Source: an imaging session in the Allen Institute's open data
# A mouse that stops for unrewarded changes, and the dendrites that mark them

This was meant to be a passive session. A mouse trained to lick for water whenever a flashing picture changed was shown the same pictures with the spout taken away. It had nothing to earn, yet it kept answering with its legs. It ran for almost the whole hour and braked at half of the changes.

In its primary visual cortex, two kinds of structure tended to treat the pictures differently. A handful of cell bodies reported which picture was showing, mostly one picture per cell, and most of them fired after the picture had vanished. Between them ran thin dendrites, probably rising from deeper neurons, which were quiet most of the time and gave large calcium events preferentially when the picture changed. The unplanned stops make it possible to ask which of these signals belong to seeing and which to acting.

## The circuit and the experiment

Layer 2/3 of primary visual cortex holds excitatory pyramidal cells that combine input from layer 4 with local inhibition and feedback, and send the result to other cortical areas. The layer is also a thoroughfare. The apical dendrites of deeper pyramidal cells climb through it towards the cortical surface, where much of the feedback arrives.

Here the excitatory neurons of a five-month-old male mouse, head-fixed on a running disc, carried the calcium indicator GCaMP6f. One plane, 175 µm deep and about 350 by 400 µm, was imaged 31 times a second. It yielded 37 active structures. Judged by shape, 29 were cell bodies and eight were pieces of dendrite. The surrounding mesh of unresolved axons and dendrites, the neuropil, gave a pooled signal of its own.

One of eight natural pictures flashed for 250 ms, followed by 500 ms of grey. It typically repeated about 12 times before another replaced it. The hour held 353 such changes and 166 omitted flashes. Grey screens came before and after, and a 30-second film was shown ten times at the end. The mouse knew the pictures from 22 earlier sessions, and this was its first passive session with them. All measurements below come from this one session.

## The mouse keeps stopping without reward

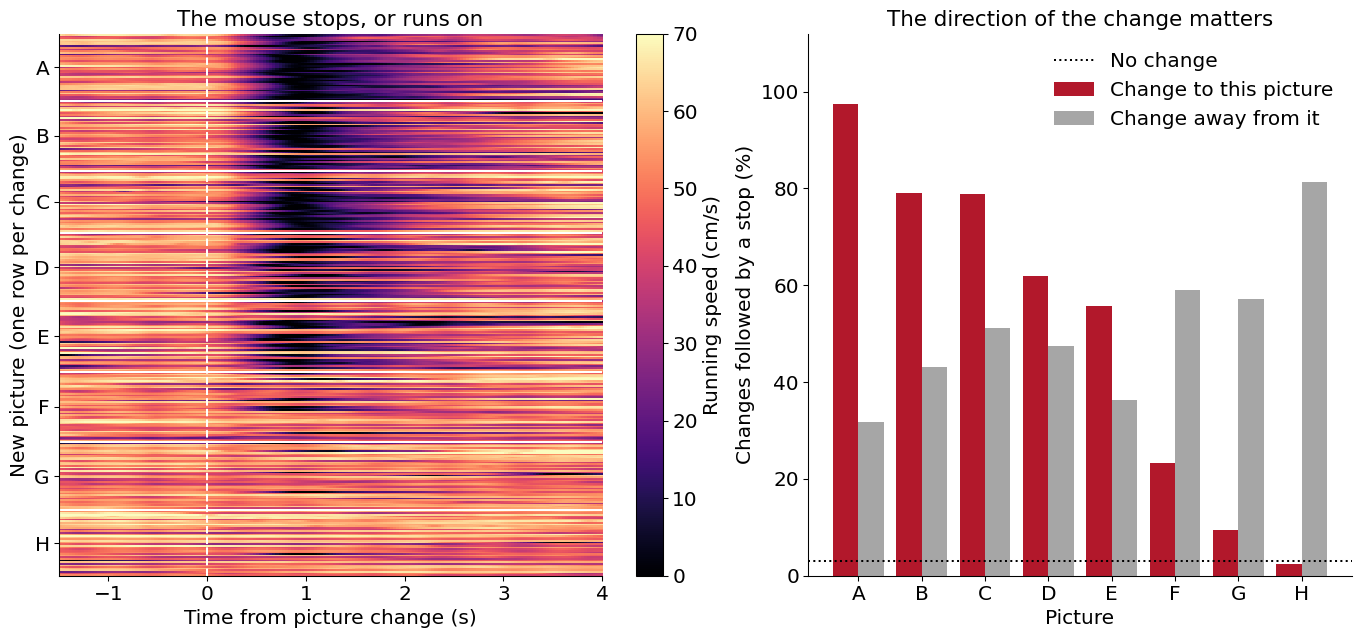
The mouse ran at a median of 49 cm/s and covered about 1.6 km in the hour. Of 332 changes that found it running, 169 (51%) triggered a stop, meaning that speed fell below half within 1.3 seconds. Only 3% of ordinary repeats did so, and 12% of omissions. The reaction was nearly all or none: 158 of those stops ended below 5 cm/s, while most other changes caused only a slight dip. Braking began about 150 ms after the new picture appeared. It did not die out, occurring on 40% of changes in the first quarter of the hour and 50% in the last.

The new picture largely decided the outcome, and the pictures are lettered here by how often they stopped the mouse. Picture A did so on 40 of 41 changes, picture H on 1 of 40. Yet changes away from H stopped it 81% of the time, against 53% for changes to the same pictures from elsewhere. The mouse could evidently tell H from the others, but reacted in only one direction.

Trained mice show a similar asymmetry in their licking, which a model built on fatiguing synapses partly reproduces (Hu and colleagues, 2021, PLoS Computational Biology). The stop is probably the remnant of pausing to drink, now run as a habit. That is an inference, since this mouse's rewarded sessions were not examined.

## Eleven cell bodies carry the eight pictures

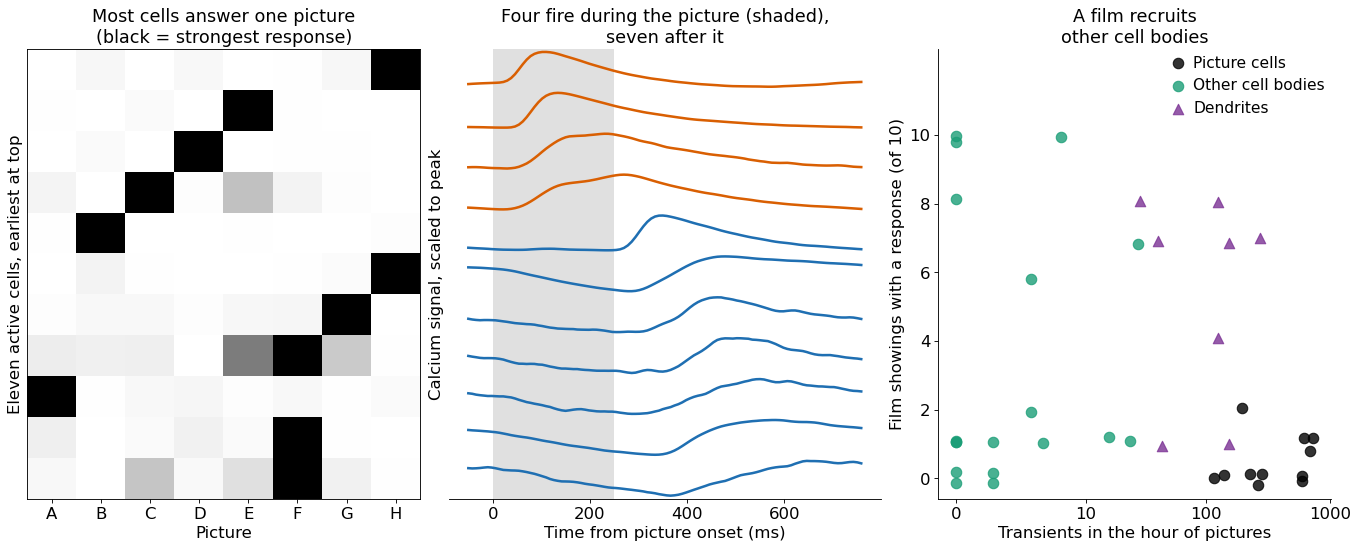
Eleven of the 29 cell bodies produced 98% of the cell-body calcium transients during the hour, between 117 and 727 each. The other 18 gave at most 28, and eight gave none. Cells had to be active at some point to be detected, so the true share of picture-driven cells is probably well below 11 in 29.

These eleven were sharply selective (left panel). In the median cell, the second-best picture evoked about a tenth of the response to the best. Every picture was the favourite of at least one cell. Together they identified the picture on 83% of held-out flashes, where guessing would give 12.5%. The most reliable cell responded to essentially every one of the nearly 600 flashes of its picture.

Several of the quiet cells were simply waiting for something else (right panel). Six responded at a fixed moment of the film on at least six of its ten showings, and three of those had not given one transient in the hour of pictures. None of the eleven picture cells responded on more than two showings. This need not mean two classes of cell. Cells silent for both go undetected, and if each stimulus drives only a few per cent of all cells, little overlap is expected by chance.

Familiar pictures are known to recruit fewer and more selective excitatory cells than novel ones (Garrett and colleagues, 2020, eLife). One possible mechanism is strong inhibition, which lets only the best-matched cells fire. This session shows how sparse the result can be, although it cannot show that training caused it.

## Most picture cells fire in the grey gap

The eleven cells fell into two groups in time (middle panel). Four early cells reached half their peak 60 to 110 ms after the picture appeared. Seven late cells did so at 300 to 490 ms, which is roughly 50 to 240 ms after it had gone. No cell fell in between. The late cells were selective too, and on their own identified the picture on 59% of flashes. The grey screen was always the same, but the cortex's activity during it depended on what had just been shown.

The late cells were not just keeping the beat. When a flash was omitted, six of the seven gave about a quarter of their usual response or less. They probably respond to the picture's disappearance, either because the return to grey is itself a local change in contrast or because they rebound from inhibition. With only one flash duration, a long fixed delay cannot be excluded.

Repetition affected the earlier and later cells differently. Among the five earliest, three weakened, with responses to the fifth to tenth flashes at 40 to 70% of the first, and two held steady. None of the six latest weakened overall. Five grew to between 1.3 and 2.1 times their first response, although three of these look flat unless the fading signal from the previous flash is allowed for. The sixth was silent on the first flash and emerged only over the next several. Stopping explains some of this growth, but four late cells still grew by 30 to 60% when the mouse ran straight through the change.

Adaptation is therefore not the whole story of repetition here. The late cells carry a picture-specific signal into the very gap that the animal must bridge to notice a change. It fades on the way: 150 ms of their activity identified the picture on about 45% of flashes early in the gap and 30% at its end. Whether any downstream circuit uses it as a memory is unknown.

## Dendrites fire when the picture changes

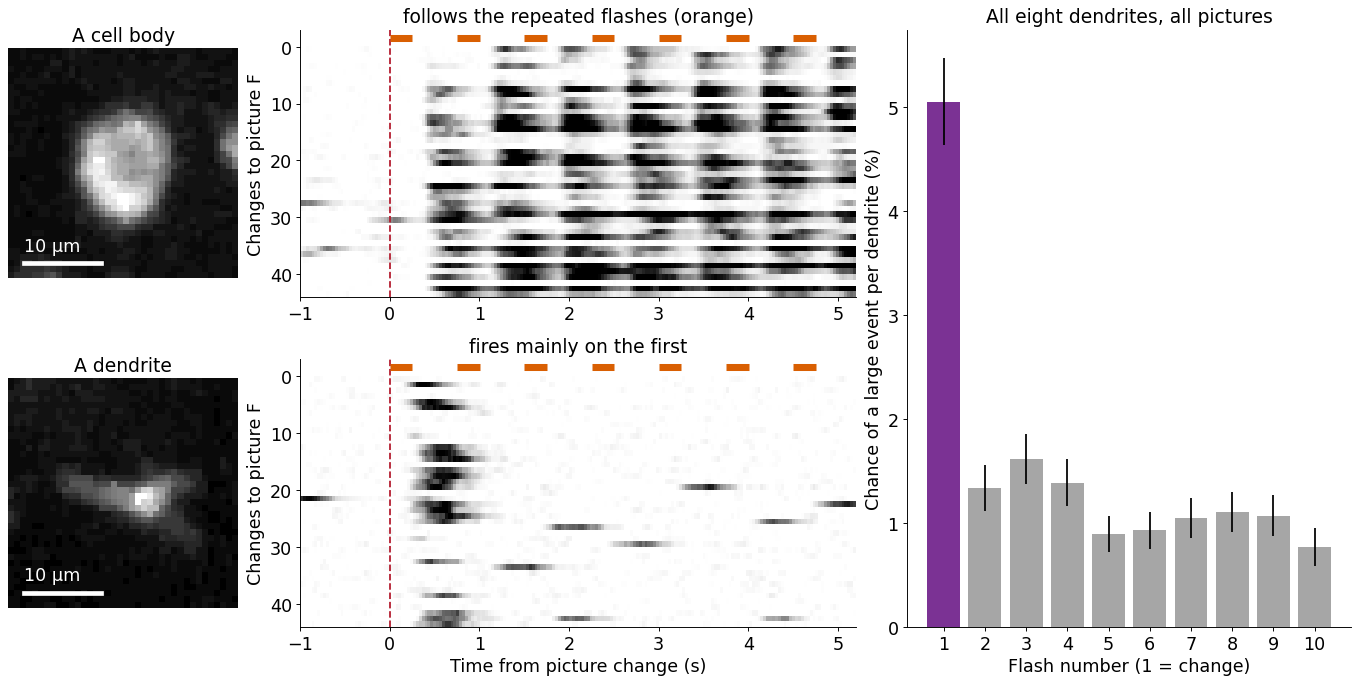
The eight dendrites were narrow streaks, spots or forks with no nucleus. Their activity was nearly independent, with correlations of 0.11 or less, so they probably belonged to different neurons. Each gave large events 0.1 to 1.8 times a minute, counting those above 60% of its near-maximal size. These events raised fluorescence by about 50 to 170%, depending on the dendrite, and lasted about 0.45 seconds at half height. Most dendrites seemed to reach a ceiling, beyond which events grew longer rather than taller.

Changes made up 7% of the flash cycles but drew 27% of the 526 large events. That is 142 events, where randomly shifted timing gave about 39 and never more than 65. A dendrite's chance of an event was 5% on a change and 1% on a repeat, and nearly the whole drop had happened by the second flash. Six of the eight dendrites showed the effect individually. The cell bodies differed only in degree. Judged by how far each transient rose, the eleven placed 14% of their large ones on changes. Three matched the dendrites, at 27 to 31%, one of them by firing during stops whatever the new picture.

The dendrites cared which picture arrived. For each one's best picture, chosen on separate trials, an event followed 21% of first flashes and 1% of repeats. The dendrite illustrated fired on 19 of 44 arrivals of picture F, and on only 10 of its 532 repeats. A cell body tuned to the same picture went on responding flash after flash. A change made events more likely but hardly larger.

The events reached half height a median of 330 ms after the change. On stops they typically began at about 200 ms, alongside or just after the first braking, which makes them an unlikely trigger. Nor are they simply its consequence. The chance of an event was 6.7% on changes with a stop, still 3.0% on changes without one, and only 0.5% when the mouse stopped during a repeat. About half of the link with stopping reflected which pictures were shown, and the rest leaned heavily on one dendrite.

These are not pure change detectors. Most events still fell on the far more numerous repeats, typically late in the grey gap. Omissions roughly doubled their rate, mostly in the first 200 ms, when a flash normally seems to suppress them. One dendrite fired on changes to pictures A, C and G, but during repeats favoured H. Five of the eight also responded reliably to the film.

In layer 5 pyramidal cells in slices of mouse visual cortex, bursts of spikes above about 90 per second ignite a calcium spike in the apical dendrite (Shai and colleagues, 2015, PLoS Computational Biology). In awake mice, apical calcium signals mostly accompany activity in the cell body (Francioni and colleagues, 2019, eLife). The events here plausibly mark such bursts in deeper neurons, set off when fresh visual drive coincides with feedback. This is a guess, because the parent cells were not seen, and saturation of the indicator could also produce the ceiling.

## The cortex registers changes that the mouse runs past

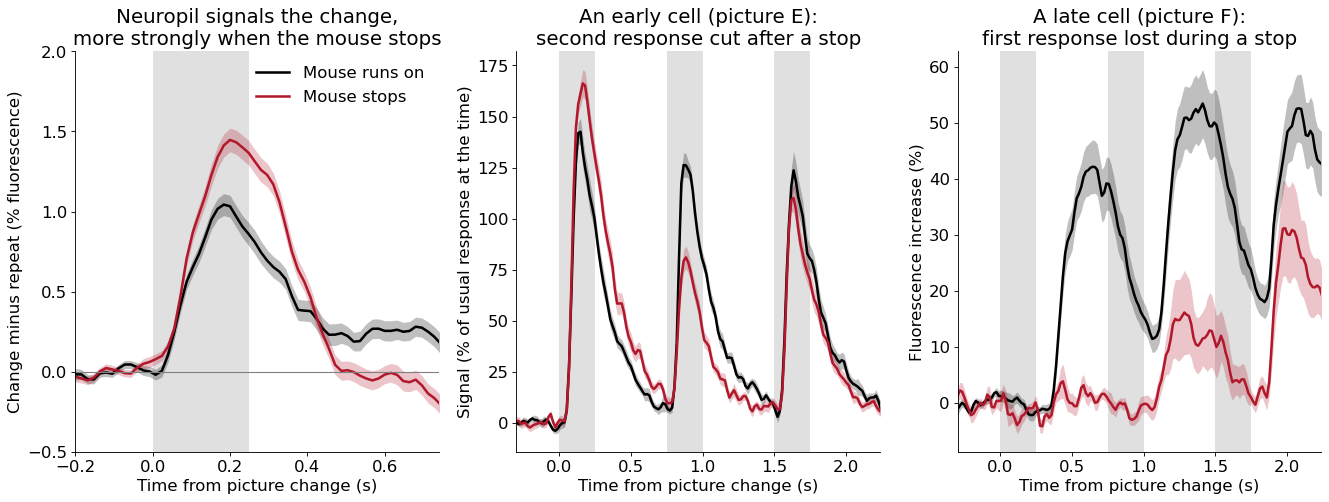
The neuropil signalled change much sooner than the dendrites' large events. Compared with repeats of the same picture, a change added a fluorescence signal that was half grown by 90 ms and peaked at 1.25% at 200 ms. It was under way before the first sign of a bodily reaction, a slight shift of the brain at about 100 ms. It appeared for all eight pictures and was absent when the mouse stopped during a repeat.

The signal peaked at 1.05% when the mouse ran on and 1.46% when it stopped (left panel). About a third of that gap reflected which pictures were involved. The rest held for a given picture, though not reliably in the first 100 ms, so it could be either a cause of the stop or an early part of it. The signal also echoed the mouse's asymmetry, being half as large for changes to H as for changes away from it.

Yet it did not settle what the animal did. Picture F evoked almost as large a change signal as picture A, but stopped the mouse 23% of the time against 98%. The cell bodies correctly identified picture H on 42 of its 44 first flashes, while the mouse almost always ran on.

The probable source of the fast signal is stimulus-specific adaptation: a new picture reaches inputs that the old one has not tired. Recovery seems slow, since the extra rest given by one omitted flash restored only about a quarter of the change signal. The decision to stop presumably depends on a wider population than this patch, or on how downstream circuits weigh each picture.

## A stop alters the next response

Because the same change sometimes stopped the mouse and sometimes did not, identical flashes could be compared across the two states. At matched times in the hour, the early cell for picture E responded about 20% more to the first flash when a stop followed, and two other early cells leaned the same way. Its response to the second flash was then about 40% smaller than when the mouse ran on (middle panel). A late cell for picture F lost its first response almost entirely, from a fluorescence rise of 41% on 33 running trials to 3% on ten stops (right panel). That cell also fell to about a fifth of its usual response in other periods of slow running.

The effect was not a uniform dimming. Of seven cells with enough trials of both kinds, five responded less to the second flash after a stop, three of them clearly. The other two responded two to three times more, though less certainly. The clear effects survived allowance for eye position and time in the session. At that flash, pupil area and most cells' resting brightness differed by less than 2%, which argues against a large shift in arousal or focus.

Running is known to raise visual responses in this area, through interneuron circuits whose behaviour depends on context (Pakan and colleagues, 2016, eLife). Losing that boost could explain the decreases, which appear within about half a second, although a stop may also involve attempts to lick. Part of what looks like adaptation after a change is probably produced by the animal's own reaction.

## Preferences hold while strength wanders

Ten of the eleven cells kept the same favourite picture in every quarter of the hour. The exception faded until it barely responded. Strength was much less stable. By the last quarter, seven cells had fallen to between 8 and 57% of their initial response, while four held steady or grew slightly.

Some of this loss is probably optical. The tissue slid sideways by about 5 µm, and one steadily fading cell dimmed by 20% relative to its surroundings, as if leaving focus. Across cells, however, dimming did not predict the loss, and the neuropil's change signal was steady after the first quarter. Slow habituation and drift cannot be separated here.

Gaze also mattered. One early cell responded nearly five times more strongly to the same picture when the eye lay towards one end of its usual horizontal range than towards the other, and four more cells varied over twofold. Such a cell probably responds to a small feature that slides in and out of its receptive field. Its apparent preference for a whole picture need not imply any recognition of the scene.

## What this suggests

In this patch of cortex, a familiar picture is carried by very few cells, some firing while it is visible and more in the gap that follows. A change adds a fast, widespread signal in the neuropil, followed about a quarter of a second later by large, picture-specific events in individual dendrites. Both occur, more weakly, even when the mouse runs on, and its stops in turn alter the next visual responses.

The most interesting possibility is a partial division of labour, in which most superficial cells keep reporting what is there while deeper cells burst when it has just become different. With eleven cell bodies and eight dendrites of unknown origin in one mouse, that remains a hypothesis. Following those dendrites down to their cell bodies would test it.

